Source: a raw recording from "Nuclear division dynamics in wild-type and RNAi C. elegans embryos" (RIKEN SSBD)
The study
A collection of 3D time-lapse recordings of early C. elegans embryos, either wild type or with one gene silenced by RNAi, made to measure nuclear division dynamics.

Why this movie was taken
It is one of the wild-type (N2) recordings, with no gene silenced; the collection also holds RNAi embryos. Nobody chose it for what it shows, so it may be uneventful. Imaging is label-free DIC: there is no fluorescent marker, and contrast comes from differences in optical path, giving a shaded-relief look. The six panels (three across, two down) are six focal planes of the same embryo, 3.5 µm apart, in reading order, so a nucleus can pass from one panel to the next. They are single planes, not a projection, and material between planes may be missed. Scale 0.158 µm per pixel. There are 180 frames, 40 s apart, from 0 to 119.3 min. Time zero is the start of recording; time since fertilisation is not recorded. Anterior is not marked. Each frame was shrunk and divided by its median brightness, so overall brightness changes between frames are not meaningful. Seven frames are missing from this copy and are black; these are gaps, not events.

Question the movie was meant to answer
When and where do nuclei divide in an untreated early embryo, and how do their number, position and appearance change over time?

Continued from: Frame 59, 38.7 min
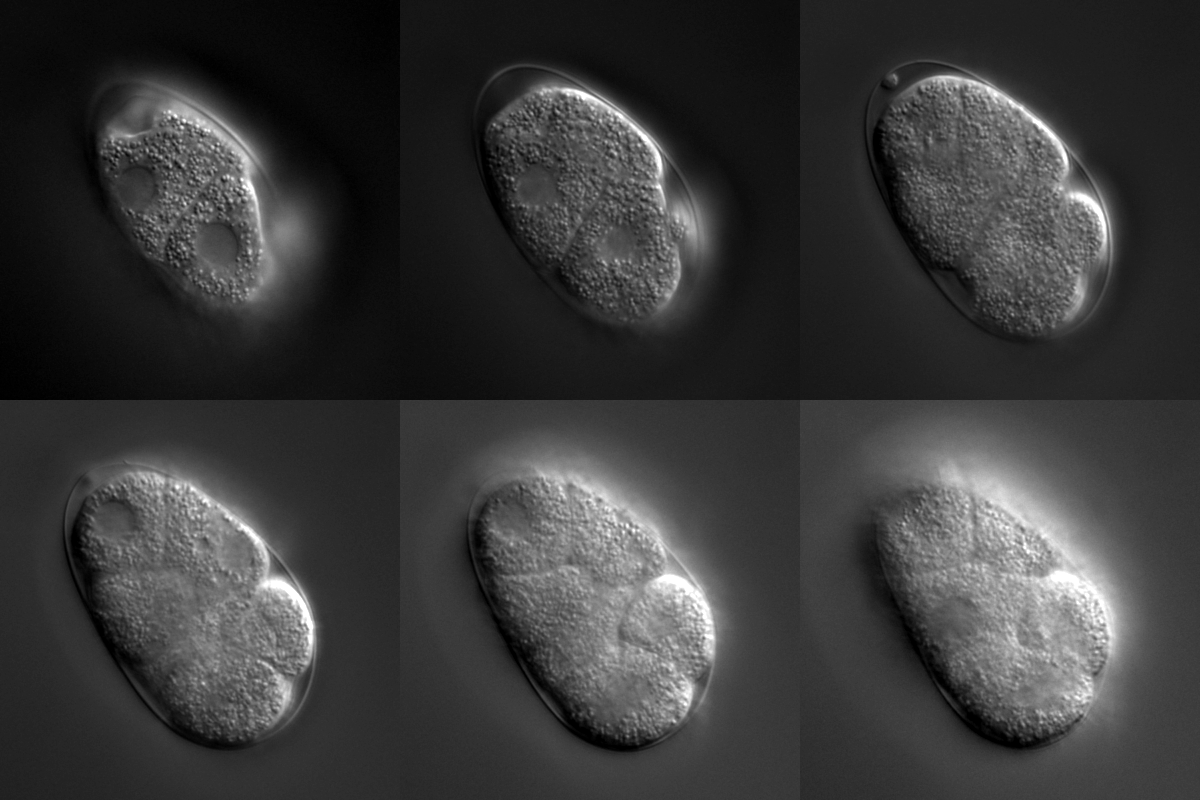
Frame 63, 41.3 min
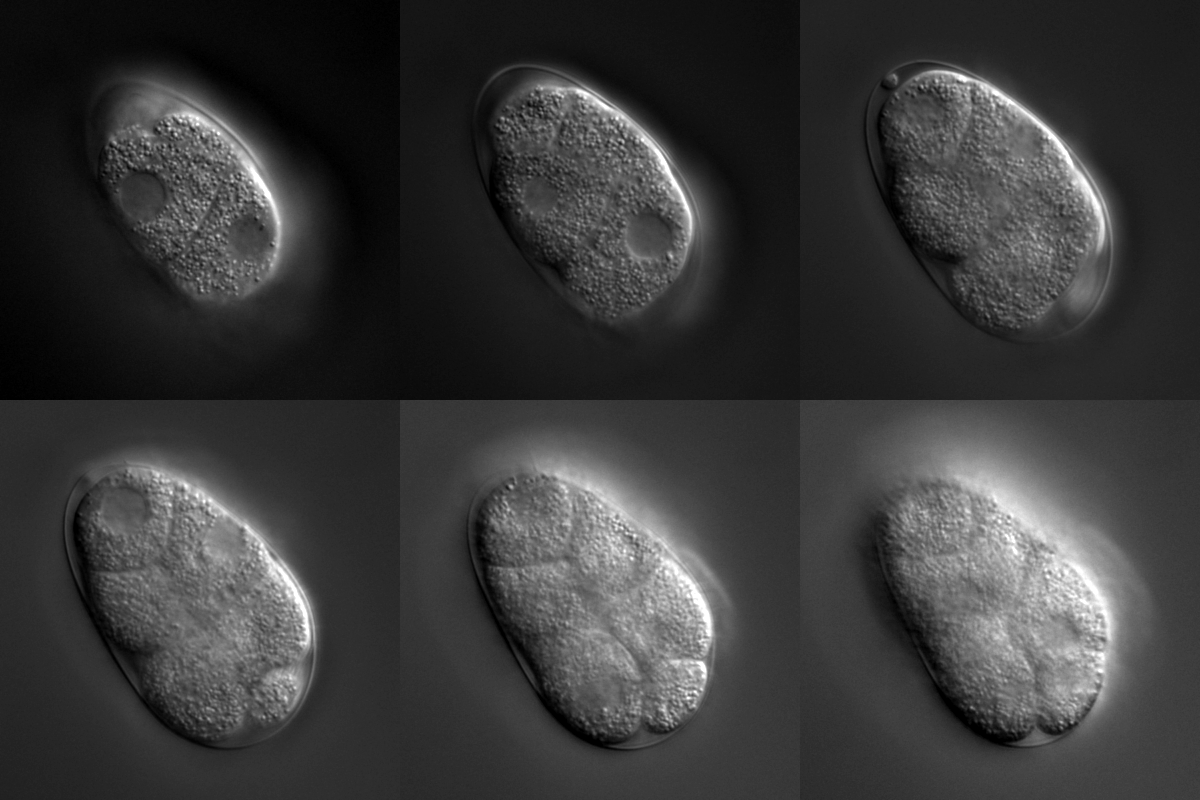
P2 divides unequally, bringing the embryo to eight cells. A notch opens at the posterior pole by 40.0 min, and by 41.3 min a boundary in the deeper planes separates a small cell on the ventral side, next to E, from a larger dorsal-posterior one. By position and size these are P3 and C; C already has a granule-poor zone, probably its re-forming nucleus. P3 forming against E fits the polarity reversal known in P2, where contact with the endodermal lineage, acting through MES-1 and SRC-1, helps orient PAR polarity and keeps germline material on that side.

E meanwhile loses its rounded outline and flattens against MS, probably as cortical tension falls and contacts broaden after cytokinesis. The shallow posterior cell, presumed ABpr, shifts its nucleus ventrally and smooths over the notch there, probably spreading over E. The clearly visible AB nuclei stay round, so these cells remain in interphase; presumed ABal's nucleus has enlarged and now also appears one plane shallower.

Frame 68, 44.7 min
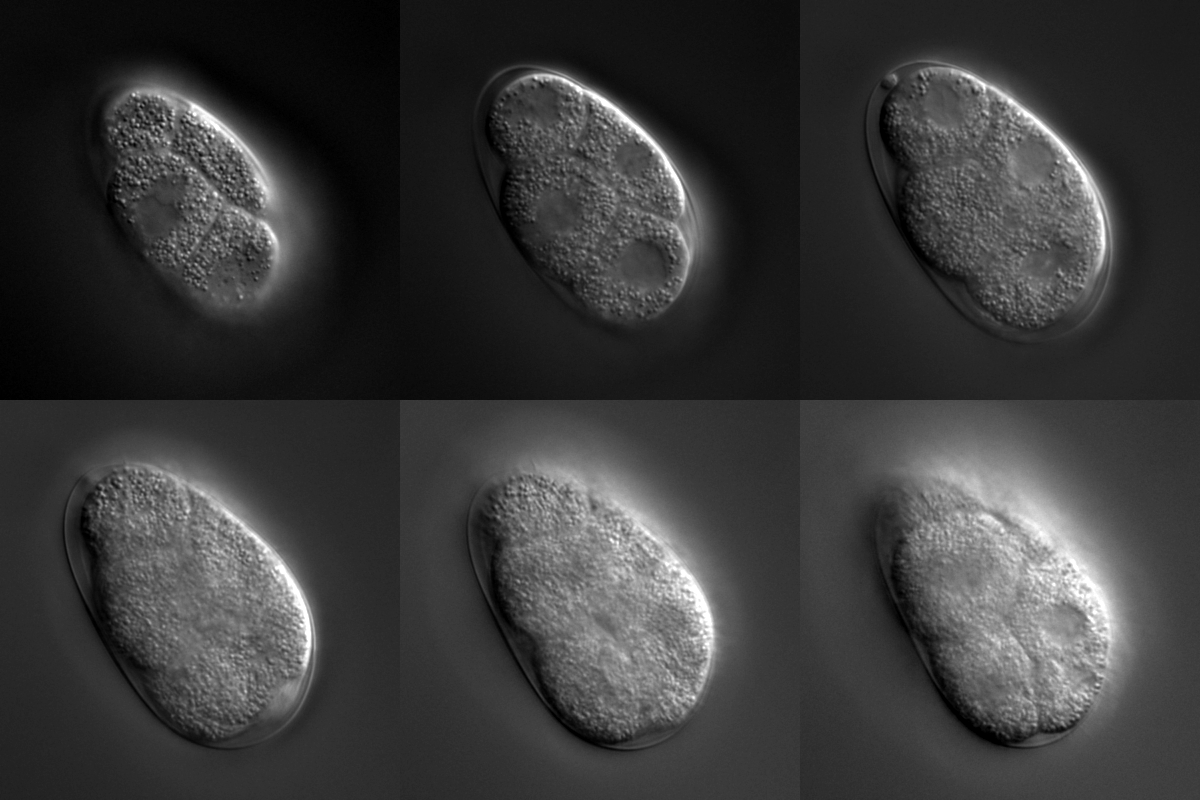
The eight cells rearrange inside the shell, with no new division. MS shifts along the ventral flank toward the shallow side: its nucleus lies between the third and fourth planes at 41.3 min, is sharpest in the third by 42.7 min and is also clear in the second by 44.7 min. ABal's nucleus rises by about one and a half planes, roughly 5 µm, over the same time. By 44.7 min MS, ABal, ABar and ABpr all share the shallow planes, with a new ventral cleft between MS and ABpr. P3 instead sinks from mid-depth to the two deepest planes, E's nucleus stays in the deepest plane, and so does that of ABpl. The polar body and shell hold their focus, so this is not focus drift.

Anterior cells therefore move toward the presumed right side while P3 moves toward the presumed left, which is a skew rather than a simple roll of the whole embryo. Other work finds MS soft and actively moving and E stiffer and rounder (PMC8484649), so MS crawling, together with ABpr spreading over E, could drive it; the cause is not visible.

C's nucleus sharpens by 43.3 min, supporting completion of P2's division. ABal and ABar, round at 43.3 min, have softer nuclear outlines by 44.7 min. They may be entering prophase, which fits the roughly 15-minute AB cycle here. ABpr's nucleus remains sharply round.

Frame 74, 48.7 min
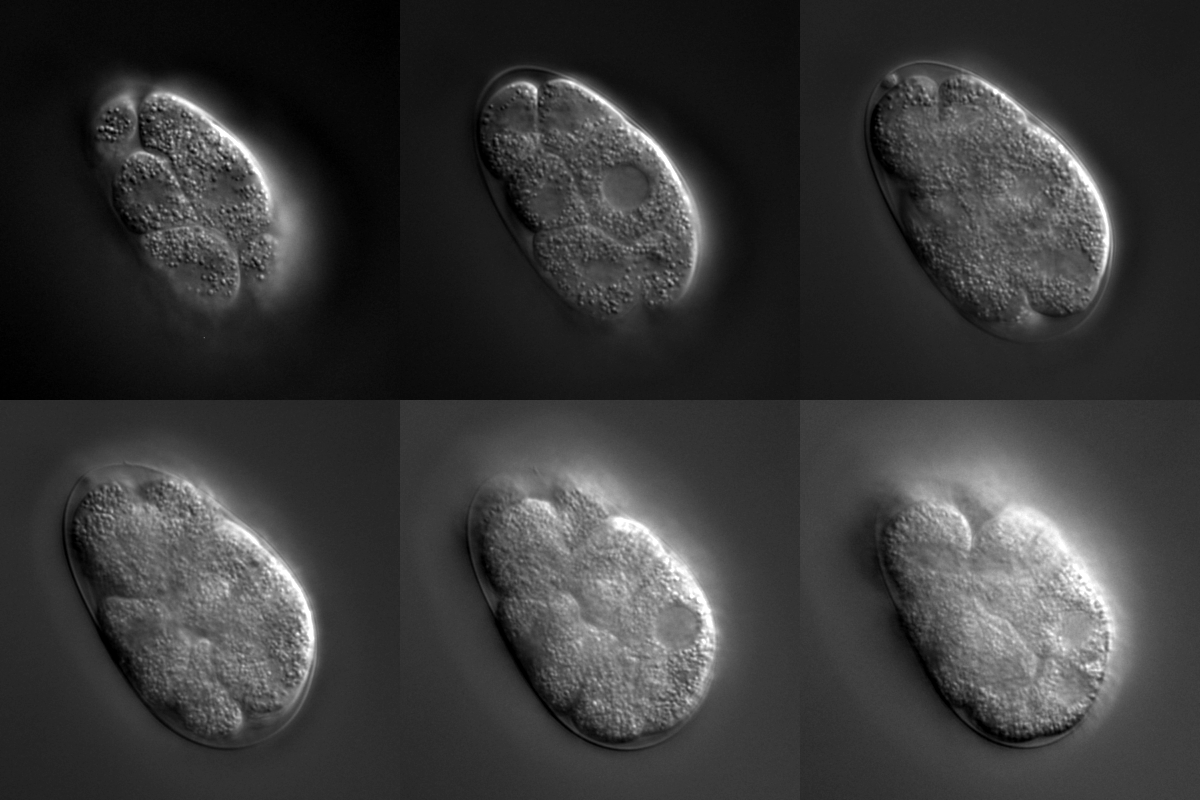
The AB lineage makes its next synchronous division, taking the embryo from eight cells to about twelve, while the P1-derived cells wait. ABal, ABar and ABpr, in the shallow planes, lose their round nuclei by 46.0 to 46.7 min, probably at envelope breakdown. In the deepest plane ABpl's smooth area also stretches into a band, most likely its spindle region. Clefts appear at the anterior and posterior ends by 47.3 min and deepen by 48.7 min, crossing that band in ABpl. ABar, at mid-embryo, forms a rounded shallow lobe, so its spindle probably tilts through depth; furrow closure there and elsewhere is unclear.

Two cells on the ventral flank, MS in the shallow planes and E in the deep ones, keep sharply round nuclei throughout, and MS's nucleus completes its shift into the second plane. P2's daughters show no furrow either. The four AB cells divide about 15 minutes after the last AB round, which fits their shared clock, while MS and E, born about 4 minutes later than the AB cells, run on slower ones.

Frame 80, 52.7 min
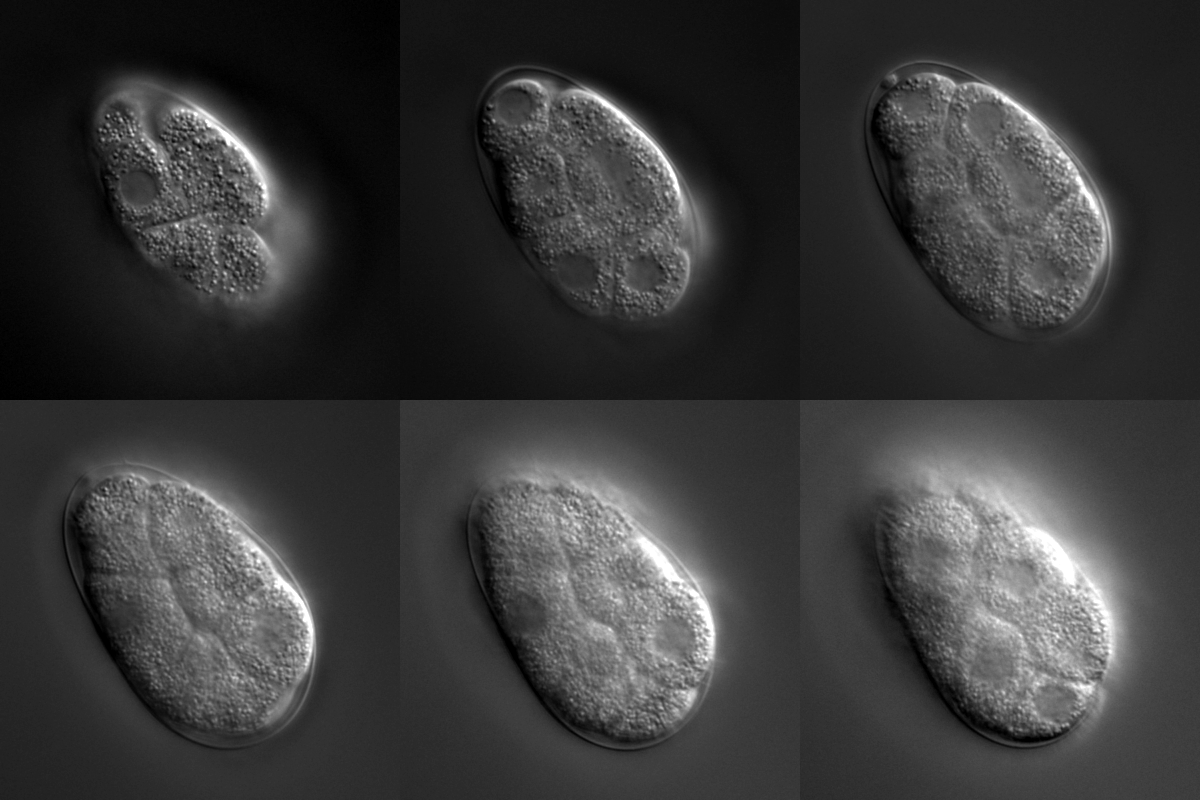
The AB lineage leaves mitosis and the embryo settles at about twelve cells, with every AB division that can be followed now completed. The posterior shallow pair is separated by a straight boundary with a round nucleus on each side, clear from about 51 min. Smooth nuclei also return in the anterior and mid-embryo cells, sharpest in the shallow planes by 52.7 min, and softer patches flank the deep anterior boundary. Import and envelope growth probably enlarge them.

The new daughters also compact: the posterior notch shallows by 50 min, the deep anterior cleft closes to a boundary by about 51 min, and the mid-embryo lobe flattens against its posterior neighbour along a straight contact. Falling cortical tension and spreading adhesion could explain this.

MS is next. Its nucleus widens into a blurred zone spanning two planes by 52.7 min, about 16 minutes after EMS cleaved, so it is probably in late prophase or at envelope breakdown. E's nucleus persists on the deep ventral flank, though softer. In the deepest plane C, larger, and P3, a small cell at the posterior end, both have distinct nuclei.

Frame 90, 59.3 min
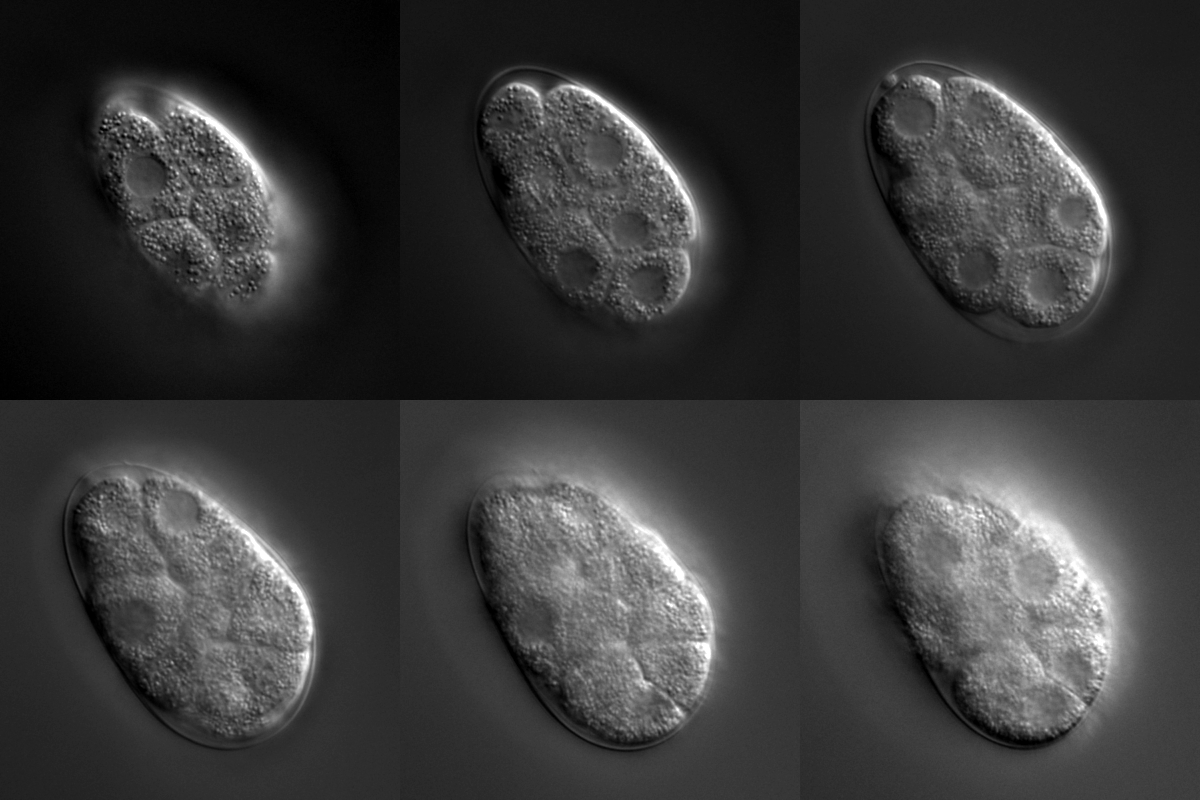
The P1-derived somatic cells now divide one after another while the AB cells stay in interphase, taking the embryo from about twelve cells to fourteen, with C in mitosis. MS furrows by 54.0 min and is deeply cleft by 54.7 min, about 17 minutes after EMS cleaved. Its two anterior-posterior daughters, MSa and MSp, have round nuclei by 59.3 min.

E follows on the deep flank, losing its nucleus by about 54 to 55 min and gaining a transverse boundary by 56.0 min. Ea then lies anterior and slightly shallower, and Ep posterior and deeper, each with a re-formed nucleus. C keeps a round nucleus until 56.0 min, then loses it by about 58 min; its cleavage is not resolved by 59.3 min. The MS, E, C order fits their lineage-specific clocks. P3 is outlined behind C and Ep at the posterior end, and its smooth nuclear area persists in the deepest plane, so the germline cell is still waiting.

The AB nuclei are large and sharply round, so these cells are probably late in interphase.

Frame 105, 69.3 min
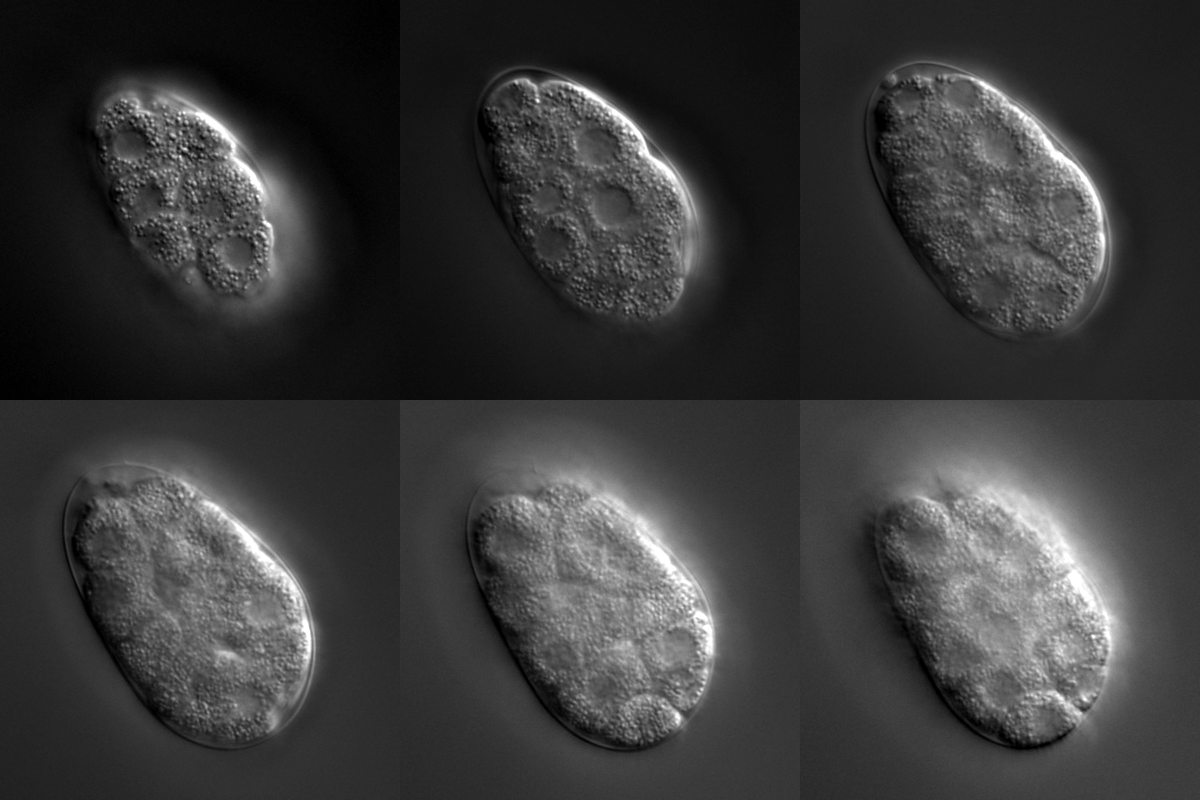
The AB lineage divides again in near synchrony and P3 divides with it, taking the embryo from about 15 cells to an estimated 24, while the MS and E daughters stay in interphase. Between 62.6 and 64.0 min, nuclei in both anterior shallow and deep AB cells lose their round outlines, probably at envelope breakdown. New boundaries appear across the anterior planes by 66.0 min, and smaller smooth nuclei re-form and sharpen through 69.3 min. Not every AB division can be followed, so the count is an estimate. The round is about 17 minutes after the last, suggesting a slightly lengthening cycle. Without growth, each cleavage partitions the same cytoplasm, so cells and their nuclei get smaller.

Rounded boundaries in the deep posterior by 62.6 min support completion of C's division. P3's smooth area, still large at 64.0 min, breaks up by 65.3 min as clefts open on the ventral flank. By 66.0 to 66.7 min a larger lobe occupies the posterior end, with a small cell wedged between it and Ep. By position these are probably D and the germline cell P4, about 24 minutes after P3 was born, a slower cycle than AB's. MSa and MSp, along the shallow flank, keep round nuclei throughout.

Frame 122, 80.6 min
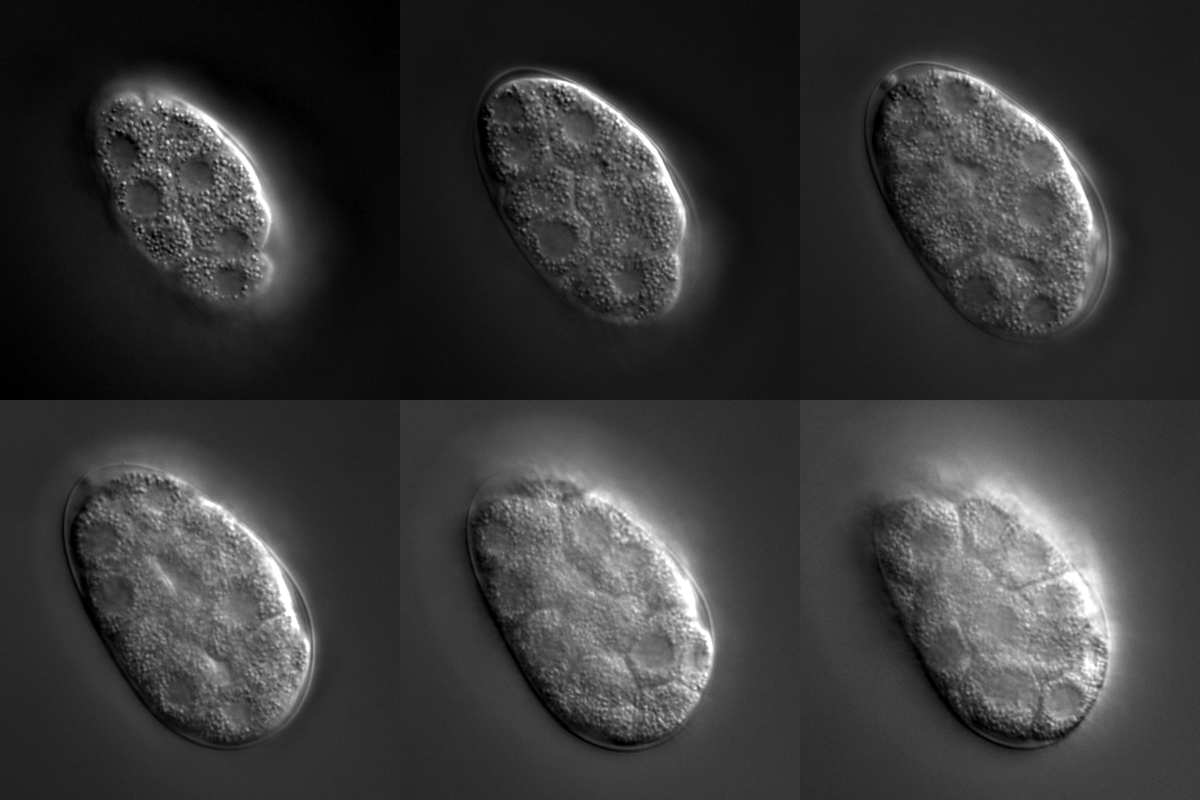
MSa and MSp now divide while most AB nuclei that can be followed stay in interphase, taking the estimated count from 24 to about 26. Both nuclei stay smooth to 74.0 min and are lost by 74.7 min, probably at envelope breakdown, and the shallow flank bulges into rounded lobes with clefts by 75.3 to 76.6 min. Four smaller round nuclei are back by about 78 min and the outline is smooth again by 80.6 min, as cells probably relax and re-adhere after cytokinesis. About 21 minutes separate this from MS's own division, slower than AB.

In the deepest plane, D's posterior lobe has sharp walls and a round nucleus from about 72 min. Between D and Ep lies the small presumed P4, which also has a nucleus.

Ea and Ep keep large round nuclei, and both shift slightly away from the ventral shell, by about 2 µm from 74 min. A thin cell profile, probably P4, lies outside Ep from about 79 min. This could be the start of ingression: in other work E daughters begin to constrict apically at the 26-cell stage (PMC10081768), but constriction itself is not resolved here.

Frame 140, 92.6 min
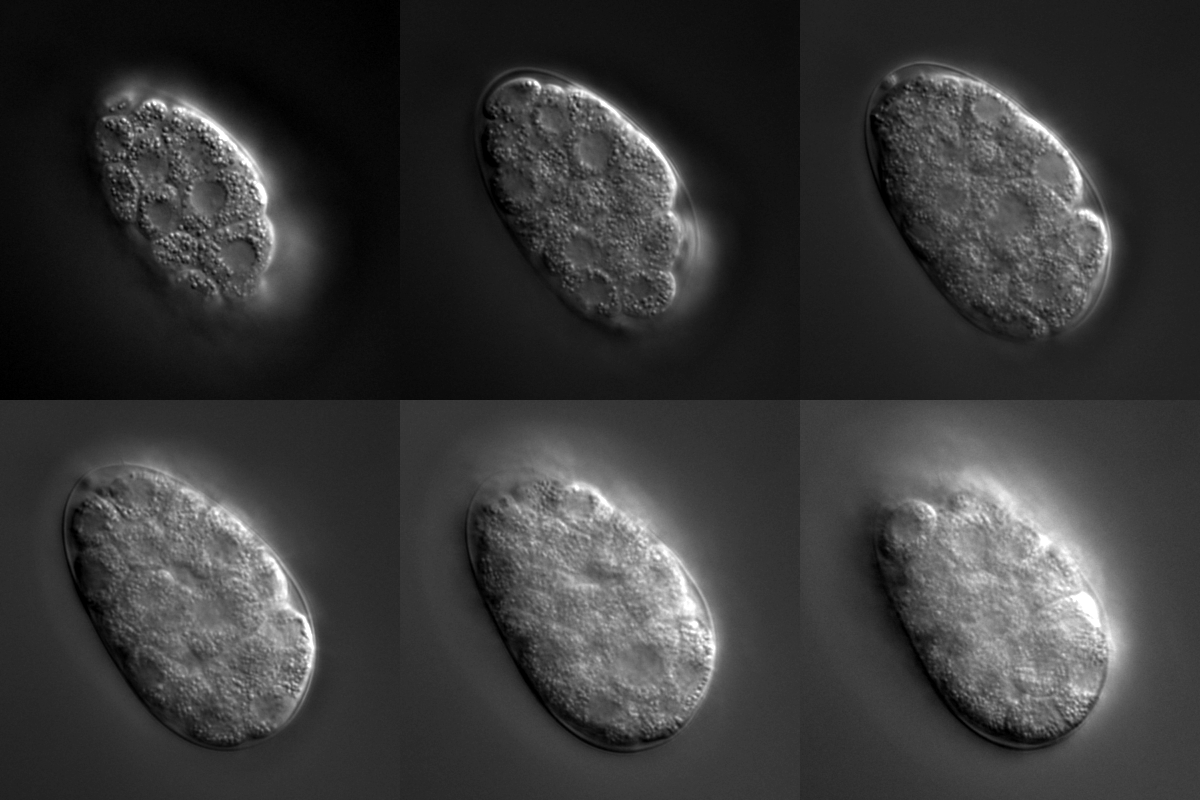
The AB lineage completes another near-synchronous round, taking the embryo from about 26 cells to roughly 44, though not every division can be followed. The deep anterior cell shows the sequence: its large nucleus softens by 84.6 to 86.6 min, a cleft appears by 88.6 min, and a small rounded lobe with a smooth nucleus follows by 90.6 min. Shallow AB nuclei also fade through 88.6 min and return by 92.6 min among small anterior lobes. About 23 minutes separate this round from the last, so the AB cycle is still lengthening. The four MS granddaughters on the shallow ventral flank keep sharply round nuclei right through it, so lineages sharing the same cytoplasm-filled shell still run separate clocks.

Just beforehand, a deep posterior cell loses its nucleus and gains a boundary at 84.6 to 88.6 min, timing that fits a C daughter.

Ea and Ep move inward without dividing: each nucleus travels about 4 to 4.5 µm from the ventral flank during this interval, staying round. The presumed P4 appears in progressively shallower planes outside them, its anterior edge marked by a deep cleft, so it is probably spreading over the surface they leave. This makes ingression likely. In other work these two cells ingress together and hold their cycle at about 40 minutes through WEE-1.1 (PMC4152275), which would keep them out of mitosis while they internalise.

